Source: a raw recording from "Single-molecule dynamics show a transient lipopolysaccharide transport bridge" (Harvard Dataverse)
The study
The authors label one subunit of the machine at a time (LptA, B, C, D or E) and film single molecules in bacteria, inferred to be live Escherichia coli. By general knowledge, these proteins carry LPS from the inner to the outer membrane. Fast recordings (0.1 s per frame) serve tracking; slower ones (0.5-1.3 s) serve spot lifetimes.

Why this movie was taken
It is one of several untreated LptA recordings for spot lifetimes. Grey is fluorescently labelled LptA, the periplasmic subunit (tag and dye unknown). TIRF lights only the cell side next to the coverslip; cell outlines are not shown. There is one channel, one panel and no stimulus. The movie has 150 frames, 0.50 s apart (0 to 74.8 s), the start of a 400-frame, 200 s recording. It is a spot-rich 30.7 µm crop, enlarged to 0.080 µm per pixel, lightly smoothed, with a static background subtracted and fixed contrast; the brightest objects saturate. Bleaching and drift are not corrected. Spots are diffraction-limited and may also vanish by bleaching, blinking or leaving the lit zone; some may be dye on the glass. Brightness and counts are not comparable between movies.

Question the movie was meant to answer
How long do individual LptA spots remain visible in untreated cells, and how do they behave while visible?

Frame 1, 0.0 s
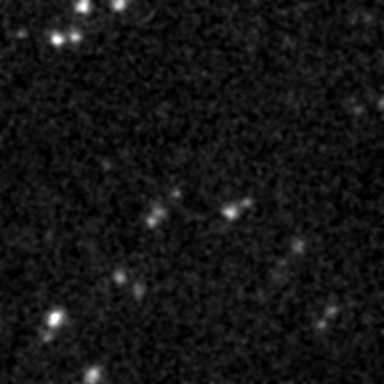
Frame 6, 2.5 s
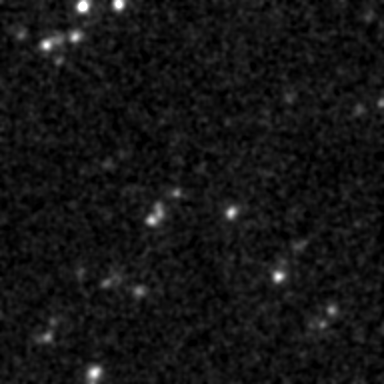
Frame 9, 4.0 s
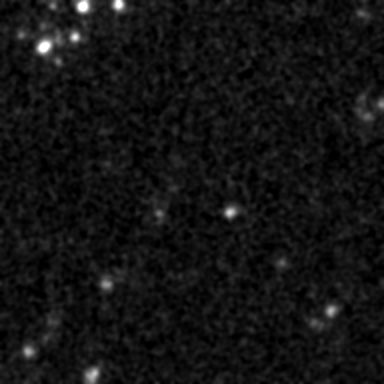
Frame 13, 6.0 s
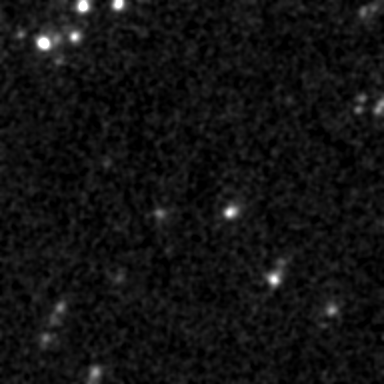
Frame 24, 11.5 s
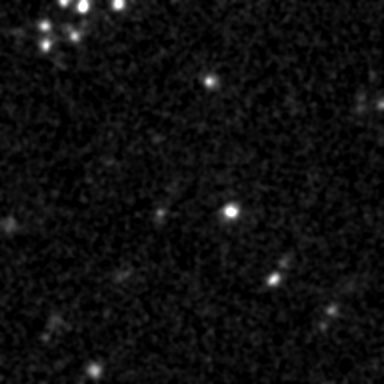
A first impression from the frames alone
LptA visit durations are too broad for one common release or bleaching rate. My earlier count of about 100 complete visits gave roughly 60% at 2 s or less and about one in eight beyond 10 s. A single exponential with 60% ending by 2 s has a time constant near 2.2 s and would leave only about 1% beyond 10 s. Holds of 17, 18 and 44 s are seen beside visits of 1-2 s under the same light. Inference: LptA has at least two bound states (for example partial docking at one membrane against a completed bridge), or sites and cells differ. Mixed dye blinking, multi-copy sites and merged successive visits could also broaden the distribution.

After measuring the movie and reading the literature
LptA visit lengths do not share one rate
In four films of bacteria, most glowing LptA molecules stay put for two seconds or less but about one in ten (103 of 1,083) stays over ten, a spread too wide for one fixed chance of disappearing, for reasons not yet tested.

The tests that would settle the cause cannot be run here: there is no fixed-dye control, no second frame interval for LptA, no cell outlines and nothing beyond frame 150. What follows is about how long spots stay visible, not proven binding.

LptA carries LPS across the periplasm. In TIRF, a molecule that stops long enough appears as a spot. The first reader claimed that visits are too varied for one leaving rate and inferred two bound states.

The pattern is real. Over four untreated LptA movies, 103 of 1,083 complete visits lasted over 10 s while about 60% lasted 2 s or less. With unfinished visits handled properly, one exponential fails in four of four movies. Artificial spots with one lifetime, planted in quiet parts of this movie, came back with one lifetime, so noise and tracking alone do not make the spread; crowded areas were not covered. Spots already present at the start outlive newcomers, as mixed lifetimes predict, even without those lasting over 50 s. One 44.5 s spot is steady and vanishes in one step, but a 17.5 s one steps down twice and is probably two dyes.

Do different places simply have different rates? Partly: durations resemble one another within patches. But two visits at the same place are too unequal for one rate per place: 329 pairs within 0.64 µm, p below 0.001, significant in four of four movies. For visits of 1.5 s or longer it holds in 162 pairs (p 0.002; two of four movies). The test behaved correctly on simulated data. Against this, with isolated visits of 1.5 s or longer the signal fades to 63 pairs, p 0.22. Few pairs remain, but crowding and mixed tracks may supply part of it.

So brief and long visits do mix at the same places. The briefest are also the likeliest to be passing molecules, blinks or broken tracks, and the long ones may be ended by bleaching. Returns to the same place show an early excess in two movies and none in the other two. Two docked states are possible, about one in four. The LptC movies are too crowded to compare.

The source paper could not be opened. Its title and this panel's purpose suggest that it plots these lifetimes. Two-component residence times are familiar elsewhere, with the bleaching controls missing here: steroid receptors (PMC5482060) and CREB (PMC4454023). This is a solid measurement of a known kind, not evidence for a new LptA state.

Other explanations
1. Two LptA docked states (partial dock against completed bridge), about 25%. For: unequal visits at the same place; similar brightness for short and long visits (58 against 62); pooled isolated low-step visits of 1.5 s or longer prefer 3.3 and 20 s (N=109, LR 22). Against: fades in isolated pairs; in the main movie alone that subset gives LR 2.5 (N=20); no membrane or partner marker; bleaching unknown.

2. Sites or cells with one rate each, as sole cause, about 5%. For: durations cluster by patch. Against: paired test and 2 um simulation.

3. Blinking or fragmentation as main cause, about 10%. For: return rate at 1.5-3 s exceeds that at 5-10 s in 2 of 4 movies (0.025 against 0.009; 0.036 against 0.024 per s). Against: not in the other two (0.035 against 0.038; 0.019 against 0.030); closing 4-frame gaps keeps LR 60-163.

4. One bleaching rate for all, under 3%: fails in 4 of 4 movies. It may still set the long component; 12-32% of frame-1 spots outlast 30 s.

5. Multi-dye, merged or glass-bound spots: contributors. Two-step 17.5 s hold for; one-step 44.5 s hold against as sole cause.

6. Noise threshold: rejected in quiet areas by injected spots; the brighter half of visits keeps LR 459.

7. Smoothing, static background subtraction, saturation and cropping: none should turn one rate into two, but the spot-rich crop raises crowding, the 75 s excerpt cuts off long holds, and blur can merge visits closer than about 0.5 um. The raw stack was not available.

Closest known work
Nearest opened: PMC5482060, live-cell residence times of steroid receptors; one exponential is insufficient, two fit, read as non-specific and specific binding, with bleach correction and several frame intervals. Same curve shape and logic; protein, organism and controls differ.
PMC4454023 (opened): CREB on its target is biexponential (2.57 and 0.21 per s), one component on a control sequence, bleaching measured at 13.8 s.
PMC10842706 (source; tried, not available): same data; component count unknown.
PMC9464220 (abstract only): flagellar stator dwell times imply at least two bound states.
PMC5078992 (opened): PBP1A/B tracking in E. coli; no comparable dwell analysis in the passages returned.
PMC12498426, PMC11458178 (opened): cite the source; returned passages give no LptA lifetime. PMC10794137, PMC12738788 (opened): nothing relevant returned.
Left as possibly new: only that LptA shows this mixed pattern, and at the same places, subject to the unread source paper.

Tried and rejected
Low threshold (DoG 12) floods with noise tracks. LptC as a control: crowding makes isolated visits short by selection. Isolated visits in the main movie alone: too few (N 34 from 1.5 s, LR 3.7; with low step N 20, LR 2.5). Step size as a state marker: short visits have slightly larger steps (1.04 against 0.95 px, p 0.06; p<0.01 in the other three movies), similar in size to localisation noise of about 0.5 px per axis; if real it favours mobile brief visitors. Time trend: brief and long visits occur in all thirds of the movies, though slightly fewer long ones late in main. Plug-in patch simulation: over-flexible at 0.8 um, so replaced by the paired test. Seven searches for the source's lifetimes found no open account.

